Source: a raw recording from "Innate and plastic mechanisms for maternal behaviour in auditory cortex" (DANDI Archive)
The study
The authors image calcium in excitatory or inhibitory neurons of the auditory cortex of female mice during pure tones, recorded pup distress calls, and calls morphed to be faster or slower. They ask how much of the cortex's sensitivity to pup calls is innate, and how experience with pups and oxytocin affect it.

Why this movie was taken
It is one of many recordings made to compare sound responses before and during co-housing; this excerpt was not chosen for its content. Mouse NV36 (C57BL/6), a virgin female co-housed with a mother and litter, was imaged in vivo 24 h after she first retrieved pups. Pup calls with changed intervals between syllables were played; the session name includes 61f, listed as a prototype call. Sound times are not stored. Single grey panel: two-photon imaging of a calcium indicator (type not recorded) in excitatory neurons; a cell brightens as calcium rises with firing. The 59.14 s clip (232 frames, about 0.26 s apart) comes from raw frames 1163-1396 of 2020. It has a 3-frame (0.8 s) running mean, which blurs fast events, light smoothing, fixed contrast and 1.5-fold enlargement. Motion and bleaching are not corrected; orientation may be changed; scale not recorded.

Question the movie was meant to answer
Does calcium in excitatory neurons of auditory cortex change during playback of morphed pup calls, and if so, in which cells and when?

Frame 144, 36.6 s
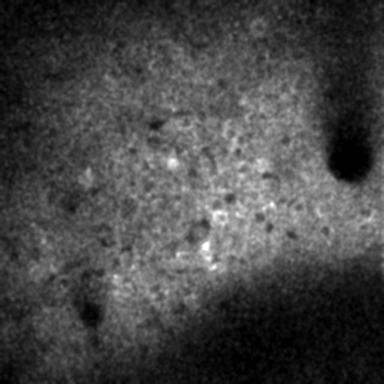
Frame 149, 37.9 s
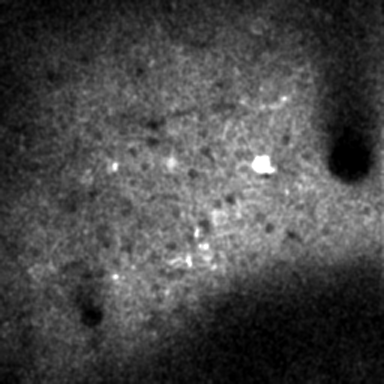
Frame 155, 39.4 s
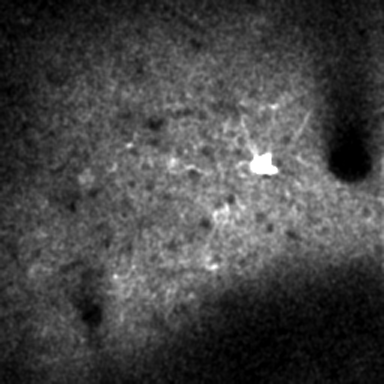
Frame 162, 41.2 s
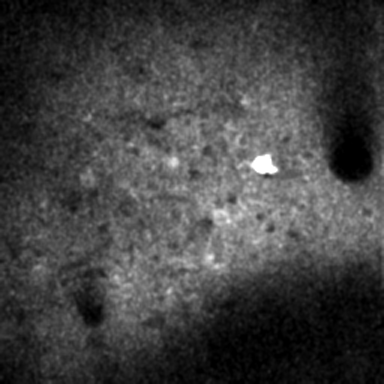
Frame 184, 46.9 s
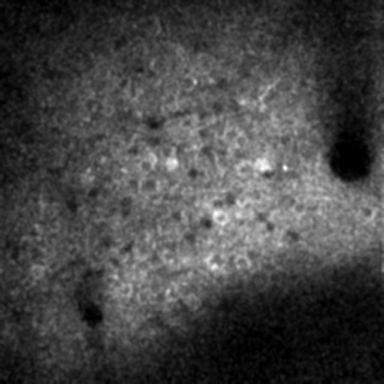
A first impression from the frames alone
A very large two-step burst in one neuron, with its dendrite visible only on the second step. Frames: the soma goes from ordinary to clipped at about 37.6 s, climbs again near 39 s, shows a dendrite only then, stays clipped to about 45 s and is near rest by 49.5 s. Its ring-shaped partner stays level. The same soma had small events near 10 and 25 s and no comparable one afterwards. The unclipped fringe halves in roughly 1.3 s, so a very high peak explains most of the apparent plateau. Inference: intense bursting recruited the dendrite, or input to the dendrite triggered the second step. A small seizure-like discharge, excess indicator or poor cell health are alternatives.

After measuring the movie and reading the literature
Neuron's branch brightens with both bursts, not one
One mouse auditory-cortex neuron brightened strongly in two steps about 1.3 seconds apart, and a thin branch that seemed to light up only on the second step had also brightened, more faintly, on the first.

What cannot be run comes first. The soma is clipped by the display, frames are 0.26 s apart and averaged in threes, and sound times are missing. So the true soma amplitude, the order of soma and dendrite below about one frame, and any link to pup calls stay untested.

One neuron in one clip brightens in two steps. Its clipped patch appears at 37.6 s, sags, and grows again to 39.4 s; the unclipped rim shows +340, then +903 units, against noise of 32. Motion was at most 0.3 px through both steps, and 0.9 px at frame 162 afterwards. This part of the first reader's account holds.

The claim that the dendrite appears only on the second step does not. In 2 of 2 measured processes there is also a first transient. The left one, placed using second-step frames, reaches z = 6.3 at frame 150, falls to 1.5, then reaches 9.7 at frame 155. Its distal half does the same, so blur from the bright soma is not enough. A simple null of 271 lines never matched the left first step. A stricter null of 400 lines, optimised as mine were, puts the left just above the 99th percentile and the right between the 95th and 99th. The left result is solid, the right moderate.

The processes grow 1.5- and 2.1-fold between steps, less than the rim's 2.5-2.8-fold, so extra recruitment on the second step is not supported. Against a simple proportional picture, three small events of the same soma show no clear dendrite signal; noise or a threshold would both explain it.

In other movies I tested three two-step events. Two are clear: the process chosen on the late step also rose on the early one. The third is marginal. In one of the clear cases my first automatic mask had missed the early rise; the frames show it plainly. Long clipped events occur in all five other movies. The same cell is quiet in the 48 h clip.

Could processing produce this? The display clip makes the long plateau and, with grain, hides the first dendrite signal. Averaging smears onsets, but the two test windows share no raw frame, so it cannot copy the second transient onto the first. The excerpt only limits how often the cell can be seen to repeat it.

Two bursts with back-propagation are the plainest cause, but that is inference. PMC6974354 already reports tightly coupled soma and dendrite transients, faster dendrites and loss of smaller events. The source paper could not be opened. Nothing new remains.

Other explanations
1. Dendrite recruited only by the second step: first transient contradicts it. About 0.05.
2. Dendritic input or a dendritic calcium spike contributing to one or both steps: not separable from back-propagation with calcium at 0.26 s and 3-frame averaging. A threshold for large events fits the absence of dendrite signal at the small soma events, but so does noise. About 0.2.
3. Motion, focus or splice: shift at most 0.3 px at frames 145-161, but 0.9 px at frame 162, after both steps. About 0.01.
4. Seizure-like discharge, excess indicator or poor cell health: isolated event, return near baseline, other movies have long events too. Not directly testable. About 0.04.
5. Right process belongs to the neighbour x302,y158: that cell peaks at frame 152, at the process's dip. Unlikely; a third cell cannot be excluded since its visible part stops about 40 px from the soma.
6. Sound-evoked: no sound times. The first step coincides with a field brightening (z 3.0, frame 149). Cannot tell.

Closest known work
PMC6974354 (nearest; passages opened): mouse V1 layer 5 GCaMP imaging. Same: dendritic and somatic transients highly correlated, slower kinetics in soma than dendrite, about 40% of somatic events attenuate with distance in an amplitude-dependent way, detection depends on threshold. Differs: V1 layer 5, distal tuft, quantitative traces; here auditory cortex, layer unknown, nearby processes, one clipped event. Left as new: nothing beyond another instance.
PMC9233502 (passages opened): tuft and basal dendrites of layer 2/3 neurons in mouse auditory cortex; discusses back-propagation as a source of global signals. Differs: fear learning, anaesthetised, no two-step burst.
PMC6664352 (abstract only): review of interpreting somatic, axonal and dendritic calcium.
PMC13475495 (abstract only): CA3 dendritic activity generally synchronous with soma.

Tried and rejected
Motion as the cause of the steps. Random texture, by simple and selection-matched nulls: left passes both, right only moderately the stricter. Neighbour as source of the right process. Fringe/core slope 0.043 +/- 0.021, too uncertain for a peak estimate. Process masks of a check contain unrelated specks, and in rec_15980943 the mask stayed flat on the early step (z about 1), against my reading; a line along the visible process and the frames show it brightening on both bursts of that cell, while the peak at frames 184-188 belongs to the cell beside it (process -24). My first report set that event aside; this corrects it.

